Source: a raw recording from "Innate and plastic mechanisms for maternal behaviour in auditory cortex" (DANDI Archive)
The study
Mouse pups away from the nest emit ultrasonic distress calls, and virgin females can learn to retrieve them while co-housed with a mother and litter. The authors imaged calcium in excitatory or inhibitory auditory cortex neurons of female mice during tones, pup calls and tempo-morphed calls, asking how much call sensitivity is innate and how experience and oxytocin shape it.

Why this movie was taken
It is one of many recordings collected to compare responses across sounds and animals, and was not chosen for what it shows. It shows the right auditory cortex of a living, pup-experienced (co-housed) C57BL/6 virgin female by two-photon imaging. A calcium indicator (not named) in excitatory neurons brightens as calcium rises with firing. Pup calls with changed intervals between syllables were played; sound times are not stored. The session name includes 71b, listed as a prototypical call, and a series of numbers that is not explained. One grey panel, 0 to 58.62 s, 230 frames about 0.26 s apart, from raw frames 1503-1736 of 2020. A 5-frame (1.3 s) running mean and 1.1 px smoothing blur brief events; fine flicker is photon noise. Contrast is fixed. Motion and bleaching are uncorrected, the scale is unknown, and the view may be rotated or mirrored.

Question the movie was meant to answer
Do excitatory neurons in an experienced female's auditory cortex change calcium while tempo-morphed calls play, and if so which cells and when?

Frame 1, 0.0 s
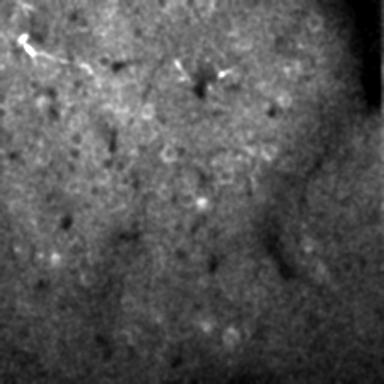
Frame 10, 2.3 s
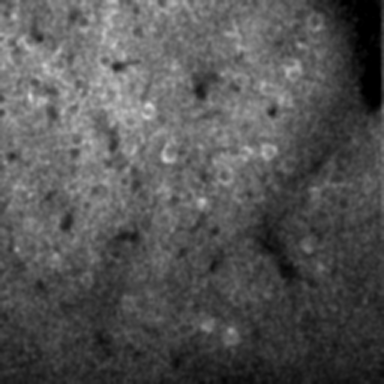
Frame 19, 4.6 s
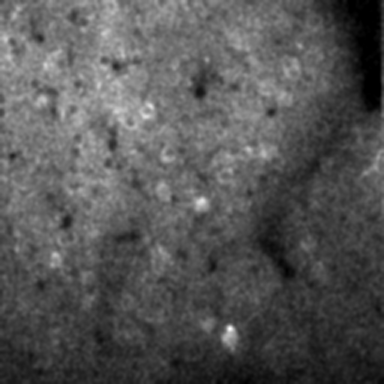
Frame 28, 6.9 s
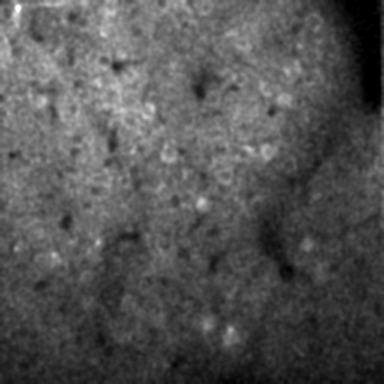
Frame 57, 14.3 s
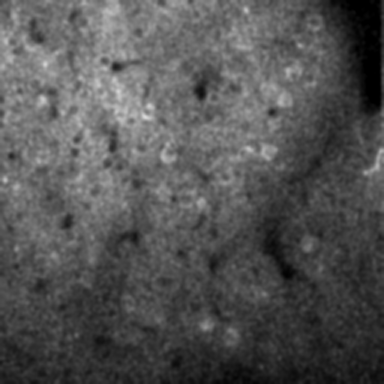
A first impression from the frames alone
The same branched process lights completely in some events and only in its thick segment in others. At 0 s and 53.5 s the thick segments and the long thin inward arm are bright together, with nearly the same shape 53 s apart. At 13.3 s, and apparently again at 45.1 s, only the thick stretch is bright. After the full events the thin arm fades first. Dendrites are known to support both local and widespread calcium spikes, so this may be one dendrite with graded spread of an event; an axon is also possible. The recurring shape in place argues against a mobile glial cell. A weaker event with the thin arm below detection would look similar.

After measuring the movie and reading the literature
Dim dendrite events still reach the thin branch
A nerve-cell branch that seemed to light only in its thick part during two weak events also lit faintly in its thin arm in both, roughly in the proportion seen in strong events (clearly in one, less surely in the other), so spread that stops part-way is not shown.

Limits first: a z-stack to show continuity, sound times, and a second recording of this process are not available, and the source paper could not be opened. The claim covers one process and four events.

At the left edge of the field a process with a thick segment and a thin arm about 60 px long lights up four times in 58 s. The first reader saw it light fully at 0 and 53.5 s but only in its thick part at 13 and 45 s, and proposed an event that spreads to a variable extent along a dendrite.

The structure and both strong events are real; the arm follows the same path 53 s apart (map correlation 0.72) with drift of at most 0.5 px. The thick segment is clipped in strong events, so I measured event size from rim pixels that never saturate. The arm is lit in 2 of 2 weak events: 67 and 119 units, above every quiet window (0 of 137 and 0 of 140). The strong events predict 83-105 and 105-133, depending on the frames used. The 45 s event therefore includes the arm. The 13 s event is less sure: its proximal arm alone is matched by 5 of 137 quiet windows and its ratio to the rim is the lowest of the four. Its distal arm and a separate branch are lit, which an event stopping at the thick segment would not give.

The arm fades early in 2 of 4 events, by 0.40 and 0.35 s in the strong ones, and not detectably in the weak ones. In other movies the thin part fell below half first in 4 of 6 pairs; one pair was reversed, one unreadable, and clipping of the thick part weakens most. Thin compartments are known to clear calcium faster (model), but that cause is untested here.

The movie's processing matters. Averaging over 1.3 s and a fixed display range hide dim arm signal and flatten bright thick signal, which is enough to make the weak events look partial. The same averaging applies to both parts, so it should not by itself create the early fading. The excerpt cuts off the start of the first event.

The nearest opened paper, PMC6974354, found tuft events mostly widespread, and apparent branch-specific ones rare, small and tested against threshold. Nothing here goes beyond it except another example in auditory cortex. Event-to-event change in the balance between branches is only a lead.

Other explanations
1. Graded or incomplete spread: E3 speaks against it (whole arm 119, predicted 105-133). E2 leaves room (67, predicted 83-105, weak proximal arm), but a local stop should spare the far end first and the distal arm is lit there (92; 0 of 137 quiet windows). About 10%.
2. Two unconnected processes at different depths, often co-active: not excluded without a z-stack; shared timing in 4 of 4 events makes it less likely. About 8%.
3. Display clipping of the thick part: adds to the visual impression; early fading in E1 and E4 remains with the unclipped rim.
4. Motion or focus: lateral drift at most 0.5 px; z-shift not measured. About 3%.
5. Mobile glial process: about 1%; same shape in place 53 s apart.
6. Triangular body as its soma: it starts about 2 s before E4 and is silent in E1-E3, so probably another cell.

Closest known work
Nearest, passages read: PMC6974354. V1 layer 5 tuft events in awake mice widespread across sibling branches (r = 0.92), under 3% branch-specific and mainly the smallest, dependence on detection threshold tested; soma slower than dendrites. Same: small events look local near the detection limit. Differs: identified cells, 120 Hz, many events, visual cortex.
PMC6821494, passages read: motor cortex, most events global, isolated ones rare, local amplitude modulation during global events allowed. Differs: soma or trunk reference, 15 Hz.
PMC6664352, passages read: review; events that do not invade all branches can pass for branch-specific ones; larger volume, slower decay.
PMC2034355, passages read: slice; surface to volume affects decay.
PMC4107854, passages read: model; diameter shapes calcium peaks and decay.
PMC9233502, search entry only: auditory cortex L2/3 tuft and basal dendrites after fear learning.
Left as new: nothing beyond one more example, in auditory cortex.

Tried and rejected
Thick-segment mean as reference: clipped in strong events. The frame-by-frame arm-thick scatter bends upward and could pass for two groups; clipping and early arm decay can produce this bend, and event means against the rim do not split. Same-mouse movies as replicates: other field. My first wording that three other-movie pairs were merely absent or unreadable was wrong: one is reversed and one mixed. General early fading: withdrawn for weak events.

